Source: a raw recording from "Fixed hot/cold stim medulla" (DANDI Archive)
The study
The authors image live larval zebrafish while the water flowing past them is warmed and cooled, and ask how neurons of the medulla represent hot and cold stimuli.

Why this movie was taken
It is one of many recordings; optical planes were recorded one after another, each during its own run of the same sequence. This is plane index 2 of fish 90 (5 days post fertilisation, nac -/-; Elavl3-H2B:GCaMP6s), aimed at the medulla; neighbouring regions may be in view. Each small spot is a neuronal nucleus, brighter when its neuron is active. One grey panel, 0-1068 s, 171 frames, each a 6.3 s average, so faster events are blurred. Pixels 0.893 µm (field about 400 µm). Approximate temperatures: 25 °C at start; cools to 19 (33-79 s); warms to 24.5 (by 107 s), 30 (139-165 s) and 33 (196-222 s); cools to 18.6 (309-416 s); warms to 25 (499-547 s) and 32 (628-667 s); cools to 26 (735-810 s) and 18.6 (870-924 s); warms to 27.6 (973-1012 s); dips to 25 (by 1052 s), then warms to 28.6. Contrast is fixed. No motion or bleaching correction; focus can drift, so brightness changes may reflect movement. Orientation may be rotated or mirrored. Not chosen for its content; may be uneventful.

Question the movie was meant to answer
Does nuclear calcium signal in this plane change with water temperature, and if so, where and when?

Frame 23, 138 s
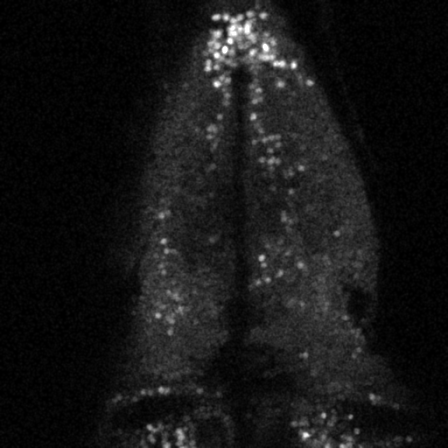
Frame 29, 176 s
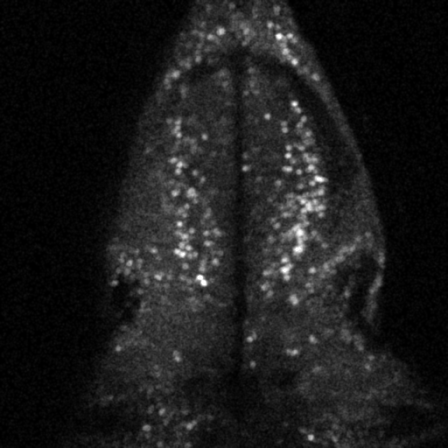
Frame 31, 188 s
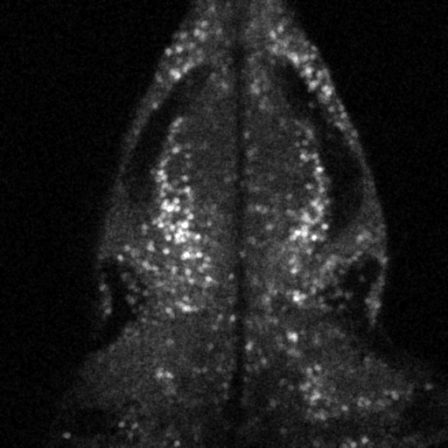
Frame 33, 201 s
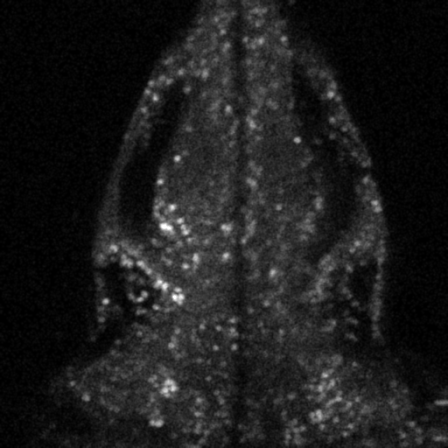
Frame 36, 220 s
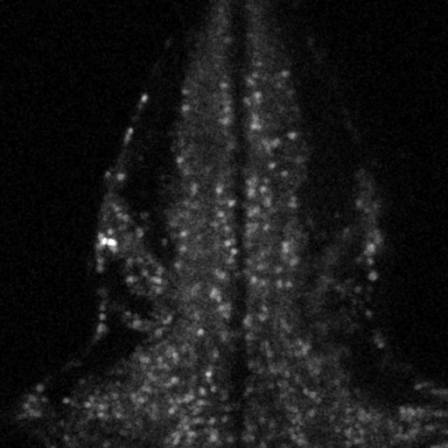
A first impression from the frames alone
Lateral neurons appear suppressed by warming and recover at constant temperature, a possible rate-sensitive signal. Frames: this patch is bright at 0-25 s (25 °C) and at the cold peak (88 s). It is almost absent at 119 s, just after rewarming, partly back at 138 s, and gone again at 151 s as warming resumes. Water is near 24.5 °C at both 119 and 138 s, so absolute temperature alone does not explain the difference. Midline, tissue edge and caudal cluster keep their form. Inference: cooling excites these cells and warming suppresses them below baseline (rate coding or post-cold rebound inhibition). The notes treat 113-138 s as having no shared change and do not describe an undershoot. Paramedian cells are not re-suppressed at 151 s, so the two groups may differ. Slight depth shifts could mimic it.

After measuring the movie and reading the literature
Cold-excited brain patch: dimming on warming unresolved
In one young zebrafish, a patch of hindbrain neurons brightens as the water cools, dims after rewarming and briefly half-recovers, but the half-recovery is about as large as the patch's ordinary fluctuations and the imaged layer shifts with temperature, so it cannot be told whether warming really suppresses these cells.

The proposal is that warming suppresses a lateral patch of cold-excited hindbrain neurons, which recover once temperature holds still. The decisive test, whether the imaged depth changed, cannot be run: there is no z-stack and no second colour. What could be tested is mixed.

The sequence of brightness is real in the pixels. The 54 nuclei of the left patch average 15-20 at 9-46 s, peak at 24.6 in the cold pulse, fall to 14.4 at 128 s, reach 17.7 at 141 s and return to 14.6 by 160 s. It survives local registration. Bright-in-cold nuclei outnumber dim-in-cold ones in six of six movies.

The recovery is weak. It is about 1.3 times the frame-to-frame spread, relative bumps at constant 25 °C are larger (2.39 against 1.48), and at 9 s the patch was as dim as at 116-122 s. Five of 54 nuclei carry about 70% of it. The right patch dims but does not recover. The strict three-step pattern occurs in 9 of 54 patch nuclei and 47 of 415 others, so the patch is not special (Fisher p 0.26).

Several measurements go the other way. Across the plane the pattern outnumbers its opposite, 56 to 23 of 469, and 14 to 1 of 267 with another detection. The patch's return exceeds that of other nuclei (p 0.015, post hoc). At the second 25 °C plateau, recovery followed by dimming on warming exceeds the opposite in five of six recordings, in other cells and planes.

Field motion can explain much of this. After rewarming the field overshoots, drifts back during the plateau and moves again on the next ramp. In four of the five other movies, the plateau-end position resembles the cold position, and the just-warmed position resembles the rewarming one, so cells focused in the cold would fade, return and fade. It is not a full account: the patch differs in brightness at nearly equal shift, and in the main movie's second plateau 50 nuclei recover and re-dim against 4, with little shift before the re-dimming.

Rate coding is not singled out. The derivative adds almost nothing at one-frame lag (0.775 to 0.781), much at three-frame lag (0.484 to 0.846), and temperature plus image shift does as well (0.843).

In the first pulse, the full pattern outnumbers its opposite in one of five other movies; the comparable plane, fish 71, shows no recovery. The record is silent and the source paper was not found. Mouse lamina I cold neurons that fall silent on rewarming are the nearest case I opened. Cold excitation with silence on rewarming is therefore familiar; an undershoot with recovery is possible, about one in seven, and unproven.

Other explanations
1. Focus or position shift with temperature as the main cause (about 22%). For: vertical field shift runs -2.7 px in the cold, 0 after rewarming, -0.7 near 134-141 s, then back to +1.0; a reversal of the same direction is seen in the plateau of 5 of 5 other movies, small in fish 73. Patch against shift r = -0.79 over frames 2-26, -0.57 over frames 20-26; the narrow-tip cluster -0.89 in the latter. In the second plateau, 4 of 5 other movies (rec_16127315, 307, 260, 235) have the plateau-end position like the cold position and the just-warmed position like the rewarming position, so cells in focus in the cold would return and vanish. Against: shift at 9-28 s (+0.2) is near that at 109-122 s (0 to -0.2) while patch brightness differs; a shift-only fit gives 18.1-19.6 where 14.4-17.7 is observed. r over frames 2-9 is only -0.25. In the main movie's second plateau the shift hardly changes between its early and late parts (0.0 and 0.1), yet 50 nuclei recover and re-dim against 4, of 261 detected in the cold (30/7 after surround subtraction), although the median nucleus keeps falling.
2. True post-cold undershoot (depression or adaptation) with slow recovery (about 12%). For: baseline-selected nuclei fall below all earlier values by 109 s; right patches in fish 90 and fish 71 dim below baseline; the second-plateau counts above. Against: selection on baseline-active nuclei favours a later fall; unrelated spots also fall; recovery missing on the right and in fish 71.
3. Rate coding with warming inhibition (about 6%): the lag-3 fit and second-plateau pattern are for it; the lag-1 fit, tie with image shift and late minimum against.
4. Bleaching alone: cannot produce the return; may add to slow dimming.
5. Swim-related firing at 134-141 s: untested.

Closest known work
PMC8374708 (passages opened) is nearest: mouse lamina I projection neurons, in vivo GCaMP6s. Same: cold-excited somatosensory neurons whose signal falls back to near rest on rewarming, even inside their response range. Differs: mouse spinal cord, fast steps, responses follow end temperature rather than rate, and no undershoot below rest in the passages read.
PMC4843090 (passages opened): insect cold receptors excited by cooling and inhibited by warming. Differs: insect periphery.
PMC10624821 (passages opened): fly projection neurons tracking rate in both directions. Differs: they respond to heating and cooling alike.
PMC13742151 (not opened): cold-responsive lateral parabrachial neurons in mouse.
Left as new if real: a drop below the 25 °C level with recovery at constant temperature in larval zebrafish hindbrain, which is not established here.

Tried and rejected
- Narrow-tip cluster and midline as stable depth controls: the cluster drifts.
- Structural matching to decide depth: inconclusive. Right half, baseline against dim, return, rewarm 0.72, 0.76, 0.74; patch 0.49, 0.51, 0.45.
- Second plateau as a repeat: the starting plane is gone after 170 s, so the patch cannot be followed; counts are for other cells. Counts from mid-plateau detection favour the pattern by selection, so I weigh the cold-detected ones: rule/opposite raw 50/4, 35/3, 89/0, 44/11, 56/7, 38/31; surround-subtracted 30/7, 21/17, 67/13, 44/5, 43/11, 50/14 (main, 341, 315, 307, 260, 235). In rec_16127341 the whole field also brightens, 8.3 to 10.1.
- Data handling: each frame averages 15 raw frames (6.3 s), which hides faster events and swim jerks and mixes small motions; it would smooth, not create, a 12-s return. Single-plane imaging without motion correction could create the dimming and return by depth change. Display gamma was inverted before measuring.
- Region names are by appearance only.

